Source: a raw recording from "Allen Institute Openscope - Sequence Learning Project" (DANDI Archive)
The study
Head-fixed mice on a running wheel passively watch three 2 s greyscale natural movie clips (A, B, C) while two-photon microscopy images four visual cortical areas at two depths each. Random-order sessions precede and follow training sessions (A-B-C for 50 min, then 20 min random order). It asks whether neurons come to predict a learned sequence.

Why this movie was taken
One recording of many, not chosen for its content. It is from the random-order part after 500 A-B-C repeats, 61 min into a session with two earlier training sessions on record. Awake female mouse 703102, 141 days, Cux2-CreERT2;Camk2a-tTA;Ai93; lateromedial visual cortex (LM), 253 µm deep. GCaMP6f in upper-layer excitatory neurons brightens when a cell fires. Left: fluorescence; right: same field as dF/F over each pixel's clip median, 0 to +39%; flickering speckle is noise. 142 frames, about 0.42 s apart (4 raw frames averaged), 0 to 59.32 s; 1.17 µm pixels; motion-corrected, cropped, smoothed. Running speed 0 throughout. Onsets (s): A -1.2, 10.8, 28.8, 30.8, 36.8, 58.8; B 2.8, 12.8, 14.8, 20.8, 26.8, 32.8, 50.8, 54.8; C 0.8, 6.8, 16.8, 18.8, 22.8, 34.8, 44.8, 46.8, 52.8; grey 4.8, 8.8, 24.8, 38.8, 40.8, 42.8, 48.8, 56.8.

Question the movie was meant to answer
Which cells, if any, change brightness, when, and is there any consistent relation to the clips or grey screen?

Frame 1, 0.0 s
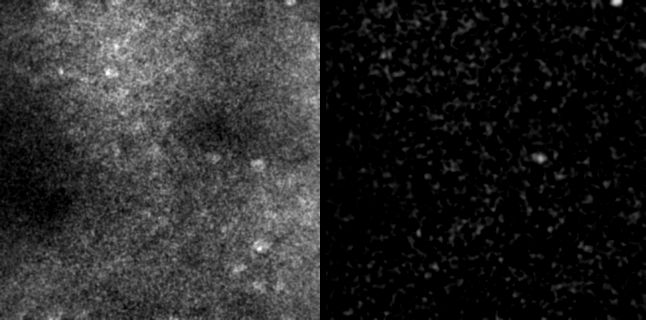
Excitatory neurons in the upper layers of LM, a higher visual area that receives strong input from primary visual cortex, are being filmed while clip A is on the screen, 1.2 s after its onset. When such a cell fires, calcium enters through voltage-gated channels and binds GCaMP6f. The signal rises within about a tenth of a second and fades over several hundred milliseconds, so each frame here blurs together any spikes within roughly half a second. Local inhibition normally keeps firing in these layers sparse. The experiment asks whether 500 A-B-C repeats have left cells signalling an expected next clip. In random order, such a cell might respond differently when that expectation is broken.

The population is mostly quiet now. Only two cells stand clearly above their own median: one cut by the upper edge of the field, and one near the middle, which matches a faint soma beside a brighter neighbour. That neighbour and several other bright somata show little dF/F, so their brightness probably reflects resting calcium or indicator level rather than current firing. The broad dark zones are probably shadows of overlying blood vessels, where activity would be harder to detect. Both active cells could be responding to A, but one frame cannot separate that from spontaneous firing.

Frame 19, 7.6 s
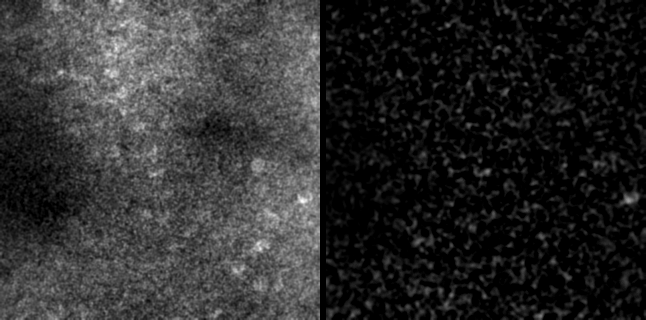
Different cells take brief turns firing, as sparse coding under strong inhibition would predict, and no population-wide response follows a change of clip. The two cells active during A are close to their median before C begins, consistent with short bursts whose calcium was pumped out.

The clearest signals come from two neighbouring somata near the right edge, about 14 µm apart. The first is up in the frame that opens C, strongest at 1.3 s and near its median by about 2.5 s. The second starts at 6.3 s, 1.5 s into grey, peaks at 6.7 s and is fading now, 0.8 s into the next C. C could have driven the first, although its rise falls in the frame that spans C's onset, so firing left over from A is possible. C cannot have started the second, which only decays through it. Neither cell repeats its burst at the other C, so spontaneous firing is the simpler guess, and anticipation cannot be tested from one instance. A lower-edge cell flares as C opens, one in the lower left corner fires late in C and again late in B, and another near the bright lower-right soma rises in grey. The mouse is stationary, so running does not explain these events.

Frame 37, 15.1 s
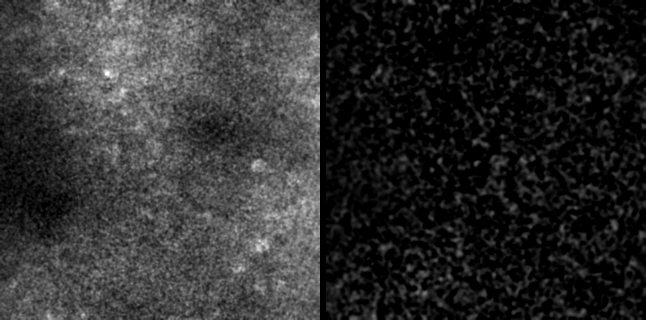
One neuron in the upper left-centre of the field fires a long, strong burst, and it begins on the grey screen. It is silent at 8.8 s, already bright at 9.7 s, 0.9 s into grey, and holds the top of the dF/F scale from 10.1 to 10.9 s. It is smaller at 11.4 s in A and nearly gone by 11.8 s. GCaMP6f normally fades faster than that plateau lasts, so the cell probably kept spiking or fired again. A did not start this burst; it could be spontaneous, a delayed response to C ending, or anticipation.

A second cell, nearer the middle, is a better candidate for A: it appears 0.6 s after A's onset, dips, is strongest at 12.2 s, 1.4 s into A, weakens by 12.6 s and fades out in B. One trial cannot establish tuning.

Both right-edge somata are quiet from 8.8 s onward. The lower-edge cell flares again as C gives way to grey, but the broader edge signals at 10.1 s may be tissue movement. In the back-to-back Bs one cell at the lower left edge fires briefly at 14.3 s, 1.5 s into the first B, and is gone by 14.7 s; the second B has drawn no clear responder so far.

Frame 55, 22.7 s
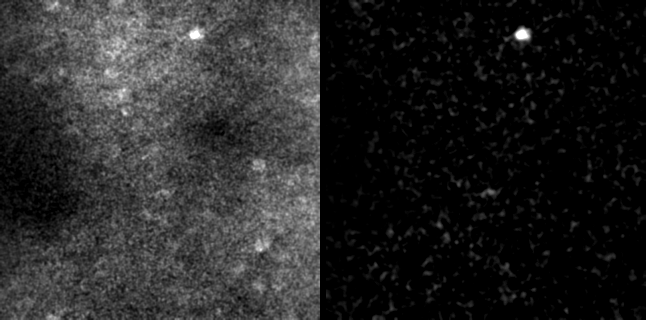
Single neurons fire strong, brief bursts one after another, while the rest of the population stays almost silent. A cell at the lower left edge, active once in the first of the two Bs, bursts more strongly 0.8 s into the second and is almost gone a frame later. In the next B a different neuron, below the middle of the field, reaches the top of the dF/F scale at 21.9 s, 1.1 s in, and has nearly vanished in the following frame. One near the upper edge, right of centre, rises weakly at 22.3 s and reaches the top now. Such peaks probably reflect several closely spaced spikes, and near invisibility beforehand fits low resting calcium. Because the upper-edge burst starts about 0.5 s before C, C cannot have begun it. A late-B response, expectation of C after the trained B-C order and spontaneous firing remain possible; no other B ended with this cell firing.

The two back-to-back Cs recruit little. A mid-field cell is weakly up at 16.8 and 17.2 s around the first C's onset. The cell that favoured A earlier is faintly active at 18.5 to 18.9 s, across the change from one C to the next, so it is not strictly tied to A. A spot at the right edge at 20.2 s is faint and lies well away from the two somata active earlier there.

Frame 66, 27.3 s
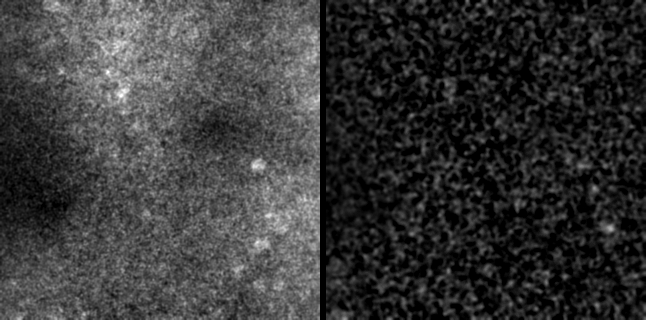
Several excitatory neurons fire during the grey screen after C, the closest clustering of activity so far, yet most of the population stays silent. The soma right of centre, bright at rest but without a clear burst until now, shows nothing above its median at 24.4 s, late in C. It is strongly active at 25.2 s, 0.4 s into grey, as a ring, because GCaMP6f is largely kept out of the nucleus. It brightens further by 25.7 s, suggesting added spikes, then fades to near its median by 27.3 s, 0.5 s into B.

Weaker signals join it at the left edge, lower right and upper left-centre. The upper left-centre one is the soma that burst in the previous grey, and it rises here at the same delay, by 0.9 s after C gives way to grey, so a delayed response to clip removal is now a candidate. The first grey, which followed B, did not recruit it. The group as a whole could share a response to C ending, or to the trained A failing to follow, but spontaneous co-activity remains possible.

Earlier, the upper-edge cell was silent by 23.6 s, so C did not sustain its burst. A cell below mid-field was already faint before C, strengthened to 24.0 s and was gone by 24.4 s. In B only one small lower-right spot rises, at 27.3 s.

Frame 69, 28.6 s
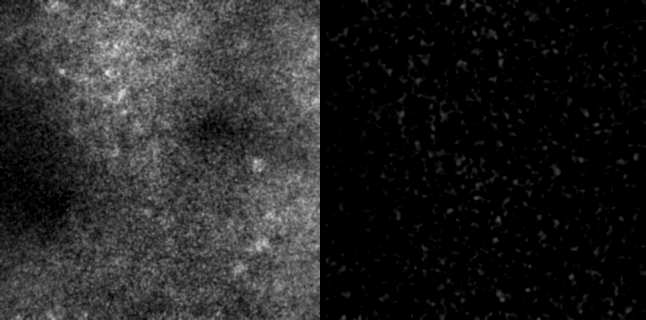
The excitatory population falls almost silent through the rest of this B, so the clustered firing seen during grey did not carry on into the clip. The one small lower-right spot, probably a soma, that was above its median 0.5 s into B is lost in the background by 27.8 s and does not return. That fits calcium being cleared after a brief event. It lies about 100 µm from the lower-right cell active in grey, so it is not leftover signal from that burst, but one frame cannot show a response to B.

The dF/F background, about 3% above its median early in the clip, has dropped to about 3% below by 28.6 s, 0.2 s before A. Earlier Bs went through a similar rise and fall. In absolute brightness the change is similar over bright tissue and over the dark vessel shadows, so it is probably light from the screen reaching the detector, and I would not read it as excitation or inhibition. No cell shows a clear rise ahead of A.

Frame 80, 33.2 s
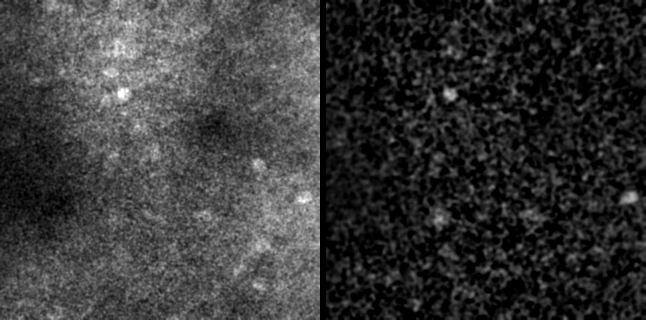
A neuron just below the middle of the field fires a brief, strong burst in the second of two back-to-back As, after the population stayed quiet throughout the first. Its soma brightens 0.3 s into the second A, is much stronger by 0.8 s, suggesting further spikes, and has almost returned to its median by 1.6 s. A cell at the lower edge follows a similar course. The first is the same soma that strengthened in C at 23.6 to 24.0 s, so it is not selective for A, and silence in the first A also argues against a reliable response to the clip. Surprise at a repeat where training predicts B is possible, but the first A also broke the trained order, following B, and drew nothing clear. In primary visual cortex, trained mice showed extra activity for omitted elements but little for substituted ones (PMC10849505), so spontaneous firing remains simpler.

By 33.2 s, 0.4 s into B, different cells are active: the upper left-centre soma that had fired in two earlier greys, and the right-edge soma that peaked late in grey at 6.7 s. Neither is therefore confined to grey. Weaker signals below mid-field appear as the field-wide background rises, as in earlier Bs, so they are less certain.

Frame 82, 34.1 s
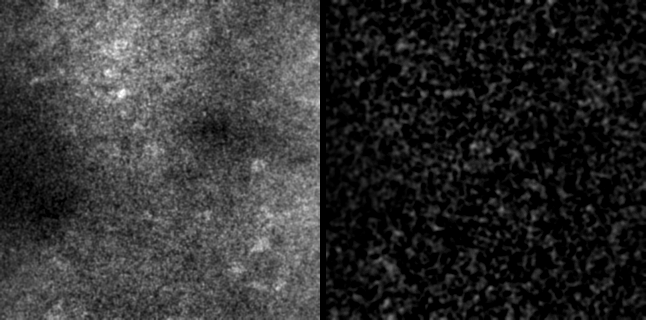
The cells active early in B stop firing within the next second, and the population is quiet again while the clip continues. The right-edge soma, strong at 33.2 s, has about half its signal by 33.7 s, 0.9 s into B, and is lost by 34.1 s. The upper left-centre soma follows a similar course: it is smaller at 33.7 s and near its median by 34.1 s, although still faintly visible at rest. A few spikes in each, followed by calcium clearance at the pace expected of GCaMP6f, would explain both.

The weak signals below mid-field vanish as the field-wide background falls, so I would not count them as firing. No replacement cell rises clearly. If the two somata were responding to B, it was to its opening; but the previous B showed no right-edge signal at a similar delay, and both cells had fired in grey, so spontaneous firing remains likely.

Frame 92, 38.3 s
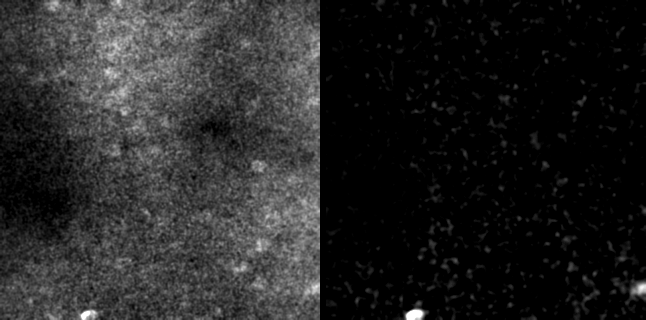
Separate, brief firing events span the change from C to A, with no shared response to either clip. Two upper-left neurons are already active at 34.5 s, late in B, and stay up at 34.9 s, so C did not start them; late B, expectation of C or spontaneous firing fits better. Both fade within the next second. A different cell, in the lower left-centre, fires 1.0 s into C and fades before the clip ends.

A cell cut by the lower edge is active 0.2 s into A, weaker at 37.4 s, then at the top of the dF/F scale at 38.3 s, suggesting renewed spiking. An upper-right soma fires briefly at 37.4 s, and one at the lower right edge is active by 38.3 s. These cells rise while the field-wide background falls, so general brightening does not explain them. The lower-edge cell lies about 100 µm from the one active in the previous A, so the two bursts are not a repeated response to the clip. It was also weakly up late in grey at 26.5 s, without A. Edge motion could contribute, but the rest of the field holds still.

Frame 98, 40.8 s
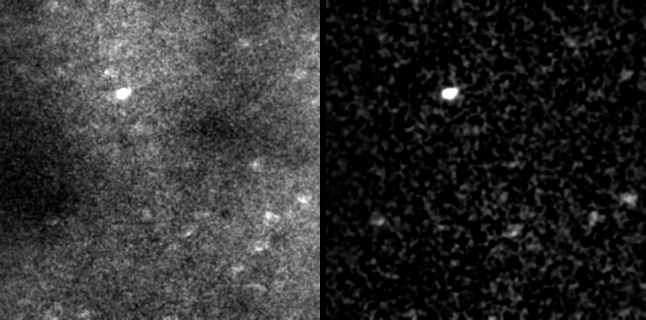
Firing passes from neurons active late in A to one strong burst deep in grey, with no shared reaction as A ends. The lower-edge cell stays strong at 38.7 s, then fades through grey until it is almost lost by 40.8 s. That is slow for GCaMP6f clearance, so it probably kept spiking at a falling rate. An upper-left edge neuron flares in the frame at 38.7 s, around the change to grey, and is gone by 39.5 s; earlier greys did not recruit it, so spontaneous firing is likely.

The upper left-centre soma is barely above its median at 40.0 s, then at the top of the scale at 40.4 s, 1.6 s into grey, and still there now. It sits at the site that fired from 0.9 s into the two previous greys, so it has now fired in three of four greys, after C, C and A. A delayed response to clip removal is a stronger candidate, though the grey after B at 4.8 s left it silent and it also fired in B at 33.2 s.

Weaker signals below mid-field and at the right edge appear now, as grey continues into grey without a visual change, so they are probably spontaneous.

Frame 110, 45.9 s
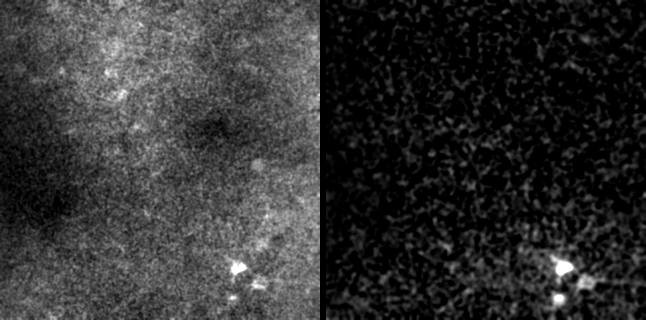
Excitatory neurons keep firing through a six-second stretch of unbroken grey, and this activity is probably generated internally. The upper left-centre soma weakens by 41.7 s and is lost in the dF/F background by 42.5 s, without restarting. Others then take over. The lower-edge cell that had fired in A is strong again by 42.1 s and stays up until 44.6 s, so A is not needed to drive it. An upper-right soma jumps at 42.9 s and is strongest at 44.2 s, suggesting repeated spikes. A lower-right soma flares as a ring at 43.3 s, the right-edge soma follows, and one of the upper-left cells from 34.9 s bursts by 44.2 s. These peaks come 4 to 5.4 s after A ended and before C began, so neither clip readily explains them. Anticipation is unlikely in random order.

C finds the upper cells fading and the lower-edge cell nearly silent. By 45.9 s, 1.1 s into C, three neighbouring lower-right spots are up, the strongest a soma with a short process, probably a proximal dendrite. The tissue between and around them brightens too, by about 7% relative to the rest of the field, which probably reflects active dendrites, axons or cells just out of focus. This could be a local response to C.

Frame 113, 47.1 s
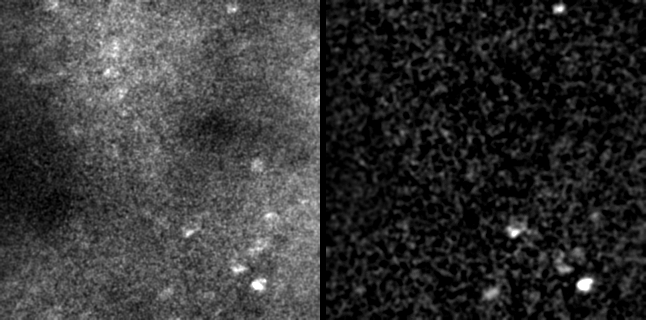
Neighbouring neurons at the lower right fire in a staggered local cluster late in C. The first soma holds its peak at 46.3 s, then falls to less than half by 47.1 s. The cell beside it goes from a faint ring to the top of the scale by 46.3 s, is largest at 46.7 s and is still bright now. A small spot below them is almost lost by 46.7 s, just as a cell below mid-field appears; that cell then strengthens. The surrounding tissue stays brighter than elsewhere until 46.7 s, so dendrites or axons near the cluster are probably active too. Shared local input is a reasonable guess, but the earlier Cs showed no comparable cluster at similar delays, so C alone does not reliably evoke it.

A cell at the upper edge is newly active 0.3 s into the repeated C. It lies about 50 µm from the cell that burst just before C at 22.7 s and was silent at the previous Cs, so nothing yet ties it to C's onset.

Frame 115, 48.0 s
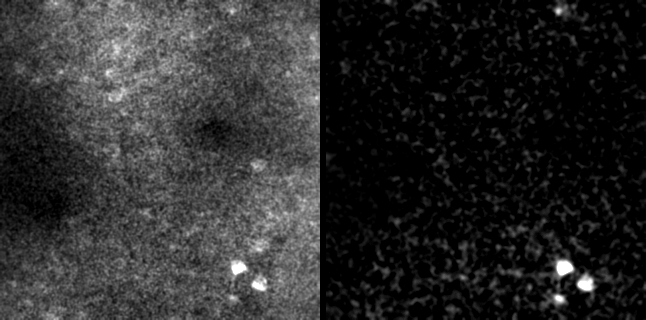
The first lower-right neuron fires again in the repeated C, at nearly the same point in the clip as before. It had fallen to less than half of its peak at 47.1 s, but is strong by 47.5 s and at the top of the dF/F scale by 48.0 s, 1.2 s into C; in the previous C it was already up at 1.1 s. The small spot below it also reappears at this delay. This pairing makes a response to one moment of the clip a better candidate. In primary visual cortex, neurons fire in episodes fixed to moments of a repeated natural movie, with a strength that varies across weeks (PMC8397750). Earlier Cs without the cluster mean that a response here would have to be unreliable or state-dependent. Slow rhythmic local activity, about two seconds apart, could look the same.

The neighbouring soma stays bright throughout, so it probably kept spiking. The cell below mid-field fades by 47.5 s and is lost by 48.0 s. The upper-edge cell strengthens to the top of the scale at 47.5 s, 0.7 s into C, before weakening. Most other neurons stay silent, so the firing remains local.

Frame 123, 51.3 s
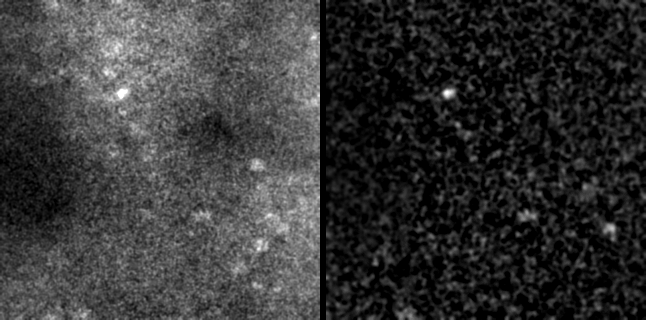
The lower-right cluster ends with the repeated C, and other excitatory neurons fire as grey replaces it. The two cluster somata are already weakening at 48.4 s, still in C, and are nearly lost by 49.2 s, so their spiking probably stopped before the clip ended. A soma above them is strong from 48.8 s, the frame in which grey begins, through 49.2 s, with weaker signals at the lower left and near the middle. It has largely faded by 49.6 s. Its rise is too close to the switch to credit confidently to C ending. It is the lower-right soma that flared deep in grey at 43.3 s, not one of the cells that fired after C at 25.2 s, so a shared response to C ending gains little support.

The upper left-centre soma is up by 50.5 s, 1.7 s into grey, and at the top of the scale at 50.9 s, only 0.1 s into B, so B did not start it; it is fading now. This is the fourth grey after a clip, of five, in which it has fired, each time from 0.9 s or later, while continued grey after 40.8 s did not restart it. At the lower right a small spot is up 0.5 s into B, at the site active 0.5 s into B at 27.3 s; the other Bs lacked it.

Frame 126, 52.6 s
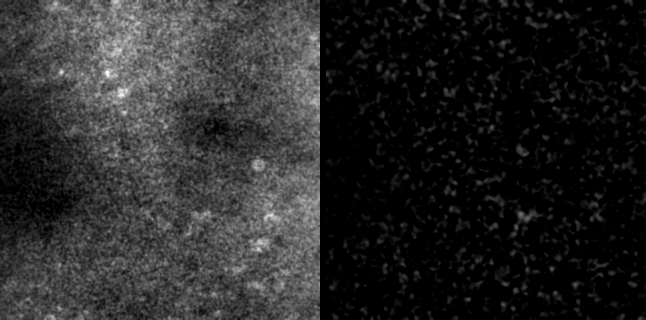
The excitatory neurons active as B opened fall quiet for the rest of the clip, and no new cell fires strongly before C. The upper left-centre soma drops by 51.7 s, stays faintly raised at 52.2 s and is near its median by 52.6 s, as expected if spiking stopped and calcium was cleared. The lower-right spot is lost within one frame, as after 27.3 s, which fits a very brief event. A weak signal below mid-field disappears with it, and the trace of a return by 52.6 s is too faint to call firing. The resting somata hold their positions, so tissue movement is not needed to explain these losses.

The background falls field-wide 1.8 s into B, after rising at 0.5 s, as in the other Bs. It also drops through each A, rises and falls with each C, and stays level in grey. The change is about the same absolute size over dark vessel shadows as over bright tissue, so it is probably stray light from the screen, although signal from axons and dendrites could contribute a little. It says little about firing.

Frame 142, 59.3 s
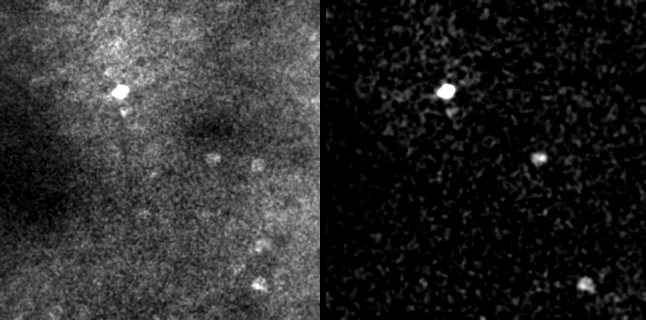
Strong firing returns to the upper left-centre in grey, but probably in a different neuron. This soma is near its median at 57.2 s, 0.4 s into grey, and at the top of the dF/F scale by 58.1 s, 1.3 s in. Its signal is centred about 5 µm from the earlier bursts and has a different outline, while neighbouring somata stayed put, so it is probably an overlapping neighbour. The earlier cell then fired in four of six greys following a clip, after C, C, A and C but after neither B. With its firing in B at 33.2 s, a delayed response to clip removal stays tentative. The new cell is still bright 0.5 s into A, so spiking probably continued.

The second soma of the lower-right cluster is strong 1.1 s into C, peaks by 1.9 s and fades slowly through B. It has now fired in three Cs in a row, after six without it, but is active again in A; its partner stays silent. The upper-edge cell from the previous C fires again 0.6 s into this one, close to its earlier delay, though silent in the first seven Cs. A right-of-centre soma fires as grey begins, is lost by 57.6 s, then bursts in A, at the site active in A at 0.0 s. Overall, firing stays sparse and no population-wide clip response appears; one minute cannot show sequence prediction.

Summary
Upper-layer excitatory neurons in LM receive visual and local input, while inhibition normally keeps their firing sparse. Spikes let in calcium, which GCaMP6f reports, so each brightening is a smoothed burst, not a spike count. For the whole minute a few neurons fired at a time, from under half a second to about three seconds, while most stayed near their median.

Activity passed between cells: single neurons burst in B at 15.6 and 21.9 s, an upper-edge neuron just before C at 22.7 s, several in grey from 25.2 s, and a lower-edge neuron in A at 38.3 s. Firing continued through the six-second grey from 38.8 s, including that lower-edge cell, so it probably has an internal source. A staggered lower-right group fired across two consecutive Cs (45.9-48.4 s). An upper left-centre soma burst at about 10.1, 25.7, 40.4 and 50.9 s, each late in or just after grey; an overlapping neighbour probably fired at 58.1 s. The mouse stayed still, so running does not explain these changes, though arousal or whisking could.

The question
The movie answers this partly. It clearly shows which cells change and when, but no relation to the clips is reliable. The best candidate is the upper left-centre soma, which began firing 0.9-1.7 s after grey replaced a clip in four of six such transitions, after C, C, A and C but not after B at 4.8 or 56.8 s. Few random shifts of its trace match this, but the cell and window were chosen after seeing the data, and it also fired in B at 33.2 s. Candidates for C are one lower-right soma, active in the last three Cs but in none of the first six, and an upper-edge cell, active 0.3-1.2 s into the last two only. The lower-right soma also fired in A at 59.3 s. A soma near the middle fired in A at 0.0 and 59.3 s, but not in the other four As, and fired in grey at 56.8 s. Sequence prediction cannot be judged; in primary visual cortex, trained sequences produced extra activity for omitted elements but little for substituted ones (PMC10849505).

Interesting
1. The upper left-centre neuron may carry a delayed signal of clip removal, since it did not restart at the grey-to-grey boundaries at 40.8 and 42.8 s. Confidence is low to moderate. Aligning its traced activity to every clip-to-grey transition in the session, separated from its neighbour and sorted by the preceding clip, and comparing against shuffled times, would test this; varying grey duration would separate removal from timing.

2. Neighbouring lower-right neurons fired in staggered order, one of them twice at about 1.1 s into C, while the tissue around them brightened by about 7%. They may share local input or follow a slow rhythm of roughly two seconds. I am fairly sure of the grouping, but not of its cause. Pairwise correlations during long grey, alongside pupil and face video, could separate these.

3. The field-wide background follows the clips on every repeat: up early in B and C, falling by their end, low through most of A, and level in grey. It is probably stray screen light, because its absolute size is about the same over vessel shadows and bright tissue, and another session of this mouse shows the same pattern. Confidence is fairly high. It must be subtracted before asking whether axons and dendrites follow the clips; imaging with the laser off would settle it.

